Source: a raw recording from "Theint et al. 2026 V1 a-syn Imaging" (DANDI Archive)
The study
Thy1-jRGECO1a mice were injected in primary visual cortex (V1) with alpha-synuclein pre-formed fibrils, which seed aggregates like those of Lewy body dementias, or with a control solution. They were imaged awake through a cranial window over the following months.

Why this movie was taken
It is one of many recordings of spontaneous or visually evoked activity, not chosen for what it shows. An awake, head-fixed mouse views gratings 4 months after injection; the file does not say which injection it got. Two-photon imaging, upper layers of V1. jRGECO1a (red indicator, shown in gray) brightens in neurons and their processes when they fire; it does not report aggregates. Left: fluorescence. Right: rise above each pixel's 30th percentile in this clip, black 0% to white +63%; faint flickering grain is photon noise. By protocol, gratings in one of 8 directions last 1 s, with 3 s of gray between; onsets and directions are not in the file. Excerpt of 150 frames, 0 to 59.6 s, 0.4 s apart, each averaging 4 raw frames, smoothed and rigidly aligned; motion in depth remains, bleaching uncorrected. Pixels 1.1 µm.

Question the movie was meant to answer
Which neurons or processes change in activity while gratings are shown, when, and how strongly?

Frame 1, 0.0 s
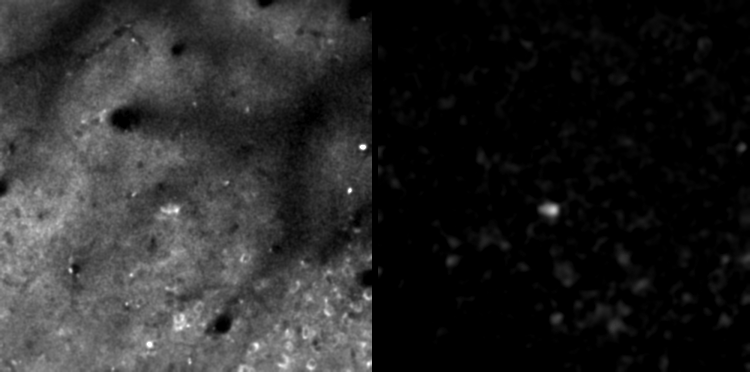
Most of this plane in upper V1 is neuropil, the felt of dendrites and axons through which visual input and local recurrent signals reach the pyramidal cells. Toward one corner the plane probably dips into layer 2, because cell bodies appear there as small rings: jRGECO1a fills the cytoplasm and is largely kept out of the nucleus. Blood vessels carry no indicator, so penetrating vessels appear as dark holes, and the broad dark bands are probably shadows of vessels nearer the surface.

When a neuron fires, calcium enters through voltage-gated channels, binds jRGECO1a and brightens it, then is cleared over hundreds of milliseconds. In mouse V1, many neurons prefer particular grating directions, so each stimulus should recruit a sparse subset. The wider study asks whether seeded alpha-synuclein alters this activity, but this animal's injection is unknown.

At this moment the network is mostly quiet. One compact structure near the middle of the field, about the size of a cell body, is well above its own baseline; it could be a soma or a cluster of processes. A few cells or processes in and near the soma-rich corner are weakly raised. Several intensely bright spots show little or no rise, so they are probably stored indicator or autofluorescent material rather than firing. Whether a grating is on cannot be told.

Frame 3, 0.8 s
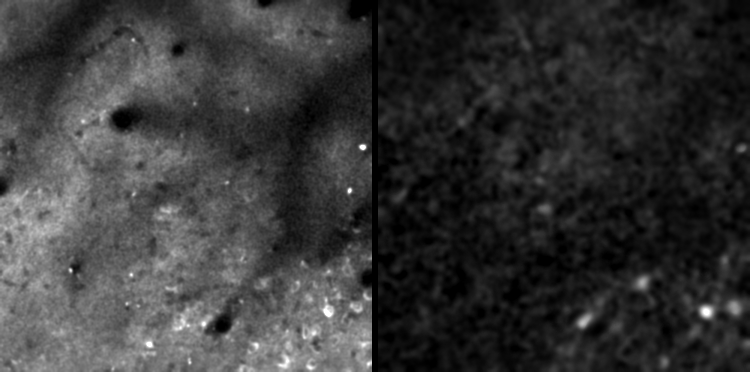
A small, scattered set of layer 2 cells becomes active while the structure near the middle of the field falls silent. That structure loses most of its rise by 0.4 s and is faint at 0.8 s, about as fast as jRGECO1a clears after a brief burst. In the soma-rich corner, several cells are raised at 0.4 s, then diverge: one climbs to the strongest signal in the field and a close neighbour joins it, while others fade. Continued spiking in the brightest cell would explain its build-up, because calcium adds up faster than it is cleared.

The neuropil also rises weakly and diffusely by 0.4 s and stays up, which could be shared input reaching many fine processes. A small movement in depth could mimic this, and some ring-shaped somata do change appearance. The bright spot beside the penetrating vessel is least secure, since vessel-wall motion can mimic activity. Sparse recruitment fits a grating response, but spontaneous firing fits equally well.

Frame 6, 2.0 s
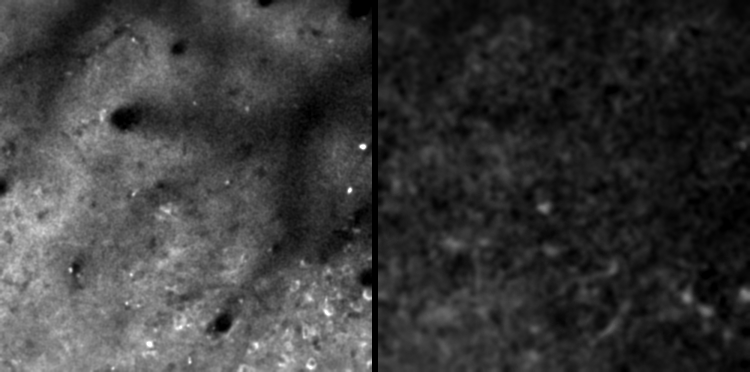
The first group of layer 2 cells falls quiet, and activity passes to other cells and processes. The brightest soma has weakened by 1.2 s and is faint by 1.6 s; its close neighbour fades even sooner. This fits spiking that has stopped, leaving pumps and exchangers to clear the calcium. A nearby cell rises as they fade, and another at the edge of the field is raised at 2.0 s.

The structure near the middle that was active at 0.0 s stays silent. A second source about 10 µm to its side, weakly raised all along, reaches about 50% above baseline at 1.6 s and is falling by 2.0 s, so these are two neighbouring cells or processes firing in turn rather than one cell bursting twice. A crescent just below them joins briefly at 1.6 s, perhaps a stretch of dendrite.

At 2.0 s thin curved processes appear near the soma-rich corner, and the neuropil on the opposite side rises diffusely. Shared synaptic input could do this, but somatic outlines also change, so a shift in depth may contribute. Grating timing remains unknown.

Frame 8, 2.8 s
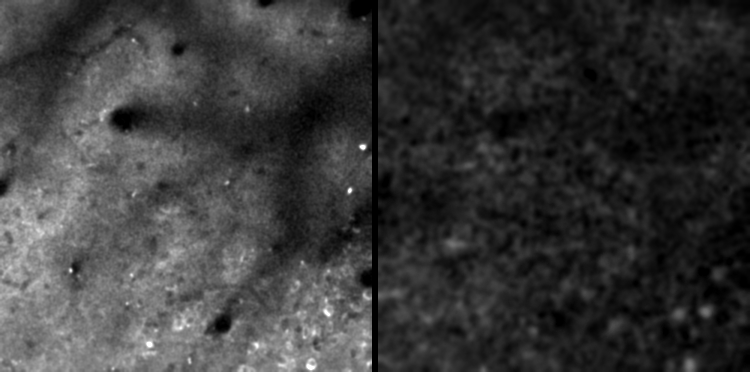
The shared neuropil rise peaks and starts to wane while a few layer 2 cells stay active or take over. The neuropil climbs further at 2.4 s, to about 13% on average and most clearly on the side away from the soma-rich corner, and drops by 2.8 s but is still about 9% above baseline. A wave of synaptic input that has begun to subside would do this, but a small shift in depth may exaggerate the peak.

The second source near the middle is close to baseline by 2.4 s, ending its burst. In the soma-rich corner one cell stays raised throughout, probably through repeated spiking. A neighbour falls silent as another close by lights up at 2.4 s and holds, and a cell at the lower border is rising at 2.4 s and brighter at 2.8 s; the edge cell fades. An elongated patch in the neuropil also persists, perhaps a dendrite or a soma just out of focus.

The thin curved processes are gone within 0.4 s, replaced by patchy light-dark texture at 2.4 s, which makes movement a likelier explanation than firing.

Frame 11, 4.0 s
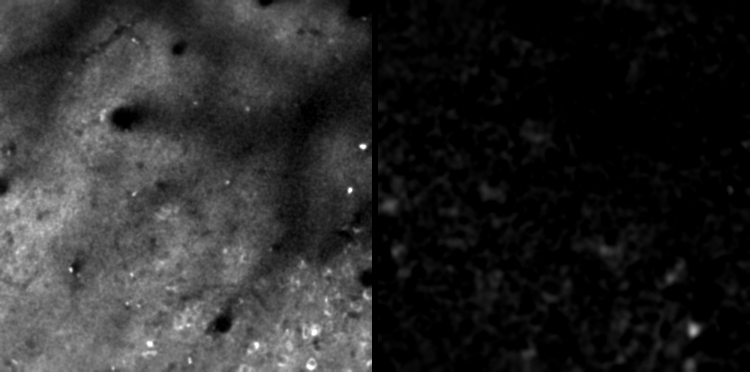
The shared neuropil signal drains away while firing moves to a new handful of layer 2 cells. The neuropil, still above baseline at 2.8 s, falls stepwise through 3.2 and 3.6 s and is at or below baseline across most of the field by 4.0 s. Waning synaptic input with calcium clearance would explain such a gradual decline, though slow movement in depth could contribute.

In the soma-rich corner, the two neighbouring cells active at 2.8 s are quiet by 3.2 s, as is the elongated neuropil patch. The lower-border cell peaks at 3.2 s and fades by 4.0 s. A cell just above it starts weakly at 3.2 s and becomes the strongest in the field, probably through sustained spiking; another flares only at 3.6 s.

At 4.0 s small patches appear at the field's opposite edge and near this corner, perhaps local dendrites. Somatic firing thus continues without a widespread neuropil rise.

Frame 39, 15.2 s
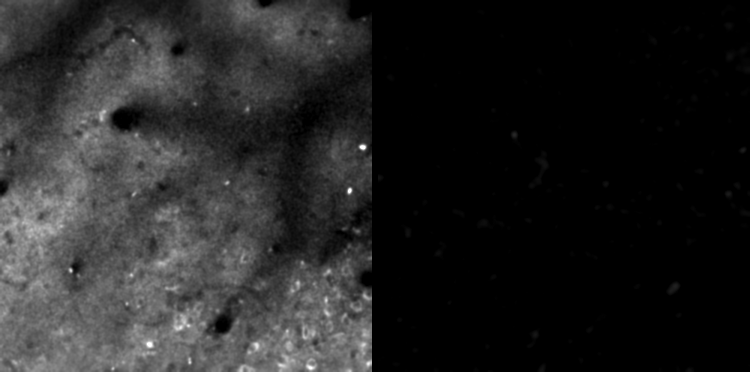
By 15.2 s this patch of V1 is nearly silent, after three strong bouts of shared activity and a weaker one. In the first, from 5.6 to 7.2 s, the neuropil rises by 9 to 12% on average; several compact structures join at 5.6 to 6.0 s, and the layer 2 cell that was strongest at 4.0 s flares again at 6.8 s. A weaker neuropil rise at 8.8 to 9.6 s recruits few cells, and by 11.2 s that cell is quiet.

The neuropil then brightens across the field at 11.6 to 12.0 s, with an edge cell firing strongly but few others, and is back at baseline by 12.8 s while a cluster of layer 2 cells keeps firing. The next rise, from 13.2 s, brings the widest somatic recruitment so far: two cells become very bright, then more neighbours join at 13.6 s. One of the two stays raised to 14.4 s, probably through sustained spiking; the other fades sooner. An elongated structure active at 10.0, 11.6 and 12.8 s is faintly raised again at 15.2 s, so it probably fires repeatedly.

Shared synaptic input, visual or arousal-related, could drive these bouts. The last two start about 1.6 s apart, so grating onsets 4 s apart cannot start both; one may follow a grating's end or be internally generated. Thin straight processes brighten at 14.4 s opposite the soma-rich corner, either active dendrites or axons, or a brief depth shift.

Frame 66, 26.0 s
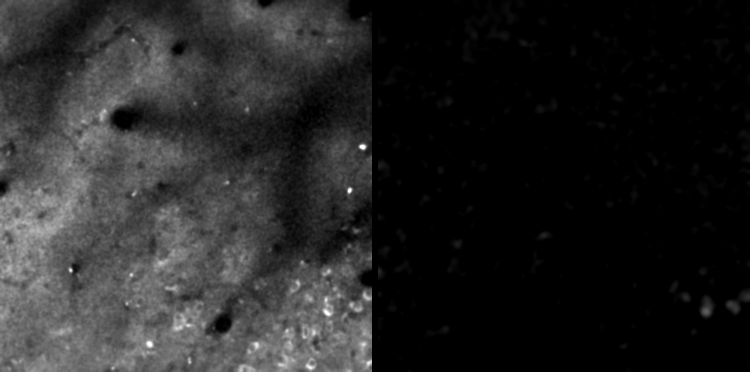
Layer 2 and the neuropil have come through three strong shared bouts, starting near 16.0, 20.4 and 24.4 s, and are falling quiet again. The first is brief: at 16.4 s the neuropil is about 12% above baseline and a few corner cells fire, one very strongly. A weaker rise follows at 17.6 to 18.4 s, with one corner cell and one distant spot active.

The second bout brings the largest neuropil rise so far, about 15% at 20.8 s, and many layer 2 cells flare with it; two neighbours are still bright at 21.2 s, and by 21.6 s the field is nearly silent. Weak neuropil rises at 22.4 and 23.2 s recruit only a few cells. One cell is faintly active at 23.2 and 23.6 s, fades by 24.0 s, then flares at 24.4 s as neuropil and several cells brighten together.

In this third bout one cell, also active at 22.4 s, builds from 24.4 s and peaks at 25.2 s, probably through sustained spiking. The elongated structure becomes very bright at 24.8 s and is quiet by 25.6 s, supporting repeated bursts. Another cell joins at 25.2 s; it and the first outlast the neuropil at 25.6 s and are dim by 26.0 s.

The spacing of about 4 s fits a grating cycle, though arousal remains possible. A depth shift may add to the rise at 20.8 s, but hardly explains this cell-by-cell turnover. The spot beside the penetrating vessel remains insecure.

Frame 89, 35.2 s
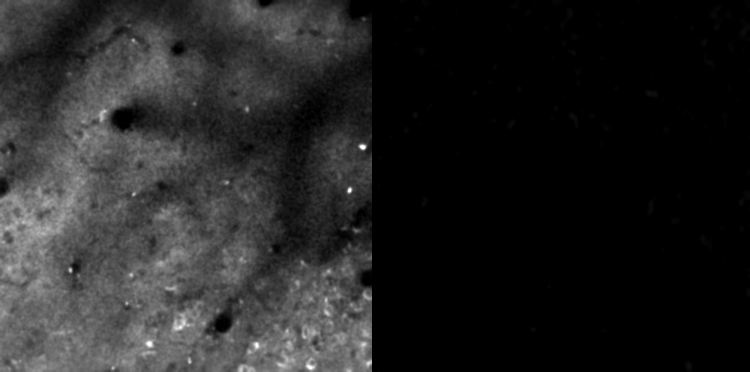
Two shared bouts recruit layer 2 and neuropil together, then leave the circuit silent by 35.2 s. The first begins at 28.4 s and is the stronger: the neuropil reaches about 14% at 29.2 s, when several corner cells fire intensely. One at the border of the soma-rich region peaks at 29.6 s and, like a near neighbour, is still bright at 30.0 s, when the neuropil has almost gone. A short weak rise follows at 30.4 s, and at 31.2 s only scattered cells fire; the strongest is gone by 31.6 s.

The second bout begins at 32.0 s. The neuropil peaks near 10% at 32.4 s, stays raised to 34.0 s and is at baseline by 34.4 s. Cells take turns within this plateau. One at the field edge is bright at 32.0 to 32.4 s and weaker by 32.8 s, and its neighbour takes over at 33.2 to 33.6 s. The border cell stays raised from 32.0 to 34.4 s, probably through repeated spiking. Three neighbours near the penetrating vessel are still active at 34.4 s, outlasting the neuropil.

Synaptic input, visual or arousal-related, probably drove both bouts. They start roughly 4 s apart and about 4 s after the one before, as a grating cycle would predict. The anatomy at 35.2 s matches its usual appearance, so the final drop is more likely real quiet than a shift in depth.

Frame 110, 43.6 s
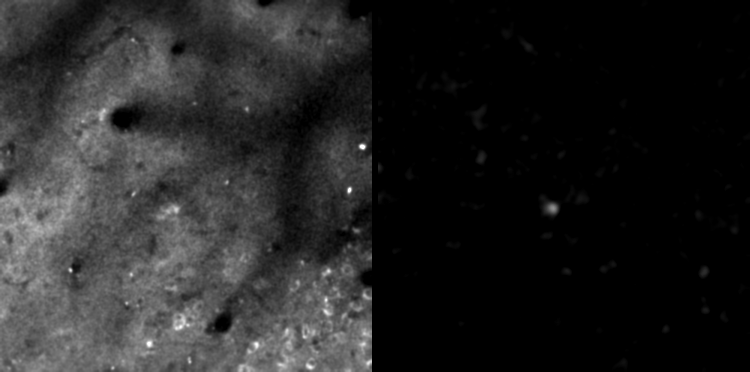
After about 5 s of near silence, another shared bout passes through layer 2 and the neuropil, and by 43.6 s only a source near the middle of the field is still clearly active. From 35.2 to 39.6 s the neuropil never rises more than about 2%, so no shared response appears near 36 s, although a few cells and one of the two middle sources fire at 38.8 to 39.6 s. The neuropil rises weakly at 40.0 s, dips, rises strongly at 40.8 s, dips again, peaks at 41.6 s near 12%, then returns to baseline by 43.6 s.

An edge cell is the strongest at 40.8 s and then fades. Another near the edge is bright from 40.8 to 42.4 s, dipping at 41.2 s, probably through repeated spiking. Two neighbours become prominent only by 42.0 and 42.4 s. The middle source that fired at 1.6 s surges to nearly 90% at 41.6 s and is almost silent by 42.8 s; its neighbour about 10 µm away, the one active at 0.0 s, then lights up at 43.2 to 43.6 s. The two again fire in turn, so the late signal is separate firing rather than one cell outlasting its input.

The bout starts roughly 8 s after the previous one, which a 4 s grating cycle with one ineffective stimulus would allow but does not prove. Oblique streaks at 41.6 s vanish within 0.4 s, suggesting that movement exaggerates the neuropil peak.

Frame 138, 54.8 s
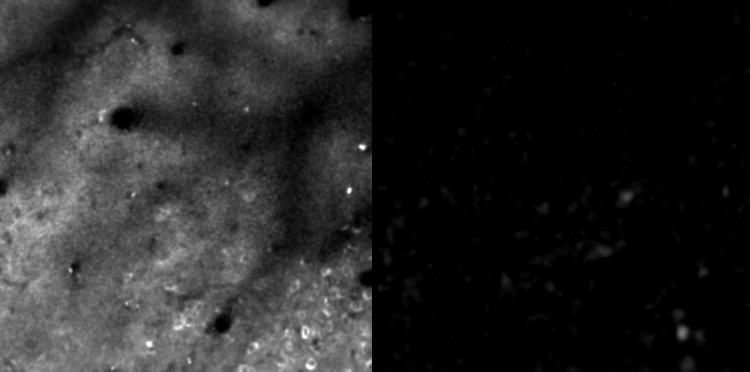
Three more rounds of shared activity pass through layer 2 and the neuropil, starting near 44.4, 48.0 and 52.0 s, and by 54.4 s only a few cells are firing. The first lifts the neuropil by about 8% and stays weakly raised to 46.4 s; two cells at the border of the soma-rich corner lead it. Between bouts, at 47.2 s, one corner cell fires alone. The second is weaker and comes in two waves, at 48.0 to 48.4 s and 49.6 s, with the same two border cells active in both; at 49.2 s they and a compact neuron in the neuropil stand out against an almost quiet field.

The source near the middle that surged at 41.6 s, not its neighbour seen at 43.6 s, flares at 52.0 s just as the neuropil begins to rise, and fades by 52.4 s. Neighbouring layer 2 cells then switch on together at 52.4 s. By 53.2 s activity narrows to one border cell, still intense at 53.6 s and faint by 54.4 s, probably sustained spiking then calcium clearance. The neuropil peaks at 52.8 s, near 11%, and is at baseline by 54.4 s. A ring-shaped soma near the lower border rises by 54.4 s and persists at 54.8 s, outlasting that shared input.

Onsets about 4 s apart are what a grating cycle would produce, with different cells joining each time, though spontaneous or arousal-related drive remains possible.

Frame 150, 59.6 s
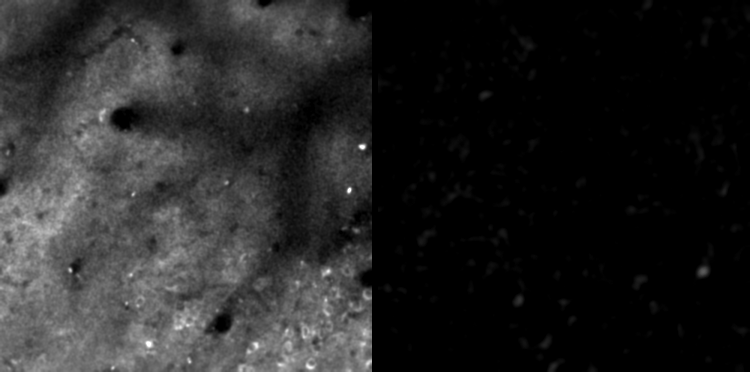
Layer 2 and the neuropil go through one more shared bout, then return to near silence. The ring-shaped soma active at 54.8 s is overtaken at 55.2 s by a cell nearer the field edge, the one that fired alone at 47.2 s; it reaches about 85%, again while the neuropil is quiet, and is falling by 55.6 s. By 56.0 s the neuropil is raised across the field, peaking near 14% at 56.8 s. One cell at the border of the soma-rich corner rises to about 100%, stays intense at 57.2 s and weakens by 58.0 s, probably sustained spiking followed by calcium clearance.

A compact structure in the neuropil flares almost as strongly, from 56.4 to 57.2 s, with thin processes extending from it. This suggests a neuron and its dendrites, silent through most of the clip, though a depth shift may help reveal them. Another compact neuron, already weakly raised at 54.8 s, peaks later, at 57.2 s.

The neuropil is back near baseline by 58.8 s; at 59.6 s the border cell is only faintly raised. Onset about 4 s after the previous bout, continuing the spacing since 44.4 s, strengthens the case for grating-locked input, but without stimulus times, arousal or spontaneous drive cannot be excluded.

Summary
Pyramidal cells and neuropil in upper V1 fire in brief shared bouts: synaptic input probably raises calcium across many fine processes, a few layer 2 somata spike strongly, and calcium is then cleared. Bouts follow a 4 s rhythm through the whole clip, less regular at first: near 0.4, 5.6, 8.8, 11.6, 16, 20.4, 24.4, 28.4, 32, 40, 44.4, 48, 52 and 56 s, with none near 36 s and extra rises within some cycles, such as 13.2 s. On average the field rises within about 0.4 s, stays up for roughly 2 s, longer than a 1 s grating, and is at baseline by about 3 s.

Different cells dominate different bouts, and some outlast the neuropil, probably through continued spiking. A border cell of the soma-rich corner is prominent from 29.6 s and strongest from 40 s. Two sources about 10 µm apart near the middle fire at different times. By 59.6 s the circuit is nearly quiet.

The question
Largely for when and how strongly, only partly for gratings. The 4 s cycle accounts for about a third of the variance in field brightness, far above chance. Four other grating recordings show a 4 s cycle too, while a black-screen recording from another mouse does not. Grating-locked input is therefore the best explanation. In other V1 work, neuropil responds to gratings more reliably than nearby cells (PMC5519560).

Neuropil rises peak at about 5 to 15%. Vessel lumens barely brighten with them and compact bright spots keep their own contrast, so most of the rise is calcium, although some peak frames (2.4, 20.8, 41.6, 56.8 s) also show movement. Somata reach 50 to 100%: the border cell about 50% at 29.6 s, 73% at 42.0 s, 81% at 53.2 s and 99% at 56.8 s; a neighbour 57% at 0.8 s and 89% at 25.2 s. Of the two middle sources, one peaks at 1.6, 38.8, 41.6 and 52.0 s, the other at 0.0 and 43.2 to 43.6 s. Without onsets and directions, latency and tuning cannot be assigned, and the injection's effect cannot be judged.

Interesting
1. The border cell's bouts grow, from about 28% near 13 s to 99% at 56.8 s, while its neighbour shows no such growth. Its resting brightness also climbs about 14% as the field dims slightly, so slow drift or rising resting calcium contributes, but seems too small to explain the growth alone. Arousal, plasticity or stimulus order could add to it. Confidence is moderate for the growth, low for the cause. Repeated directions with pupil, running and z-drift tracking would test it.

2. The border cell joins successive bouts near 40, 44, 48, 52 and 56 s in varying strength, whereas one corner cell fires at 47.2 and 55.2 s, between bouts. The first may be broadly tuned or state-driven (V1 pyramidal responses grow with locomotion, PMC5030095); the second may prefer the gray screen or fire spontaneously. Confidence is low to moderate for the first and low for the second. Stimulus times, neuropil subtraction and tuning curves would decide.

3. The bout expected near 36 s is missing: the neuropil stays within about 2% of baseline until 40 s. The anatomy looks normal at 35.2 s, so a depth shift is unlikely. Adaptation, reduced arousal or a weakly effective stimulus could suppress it. Confidence is moderate that the gap is real, low for the cause. Aligning many trials to grating onset and behaviour would test this.

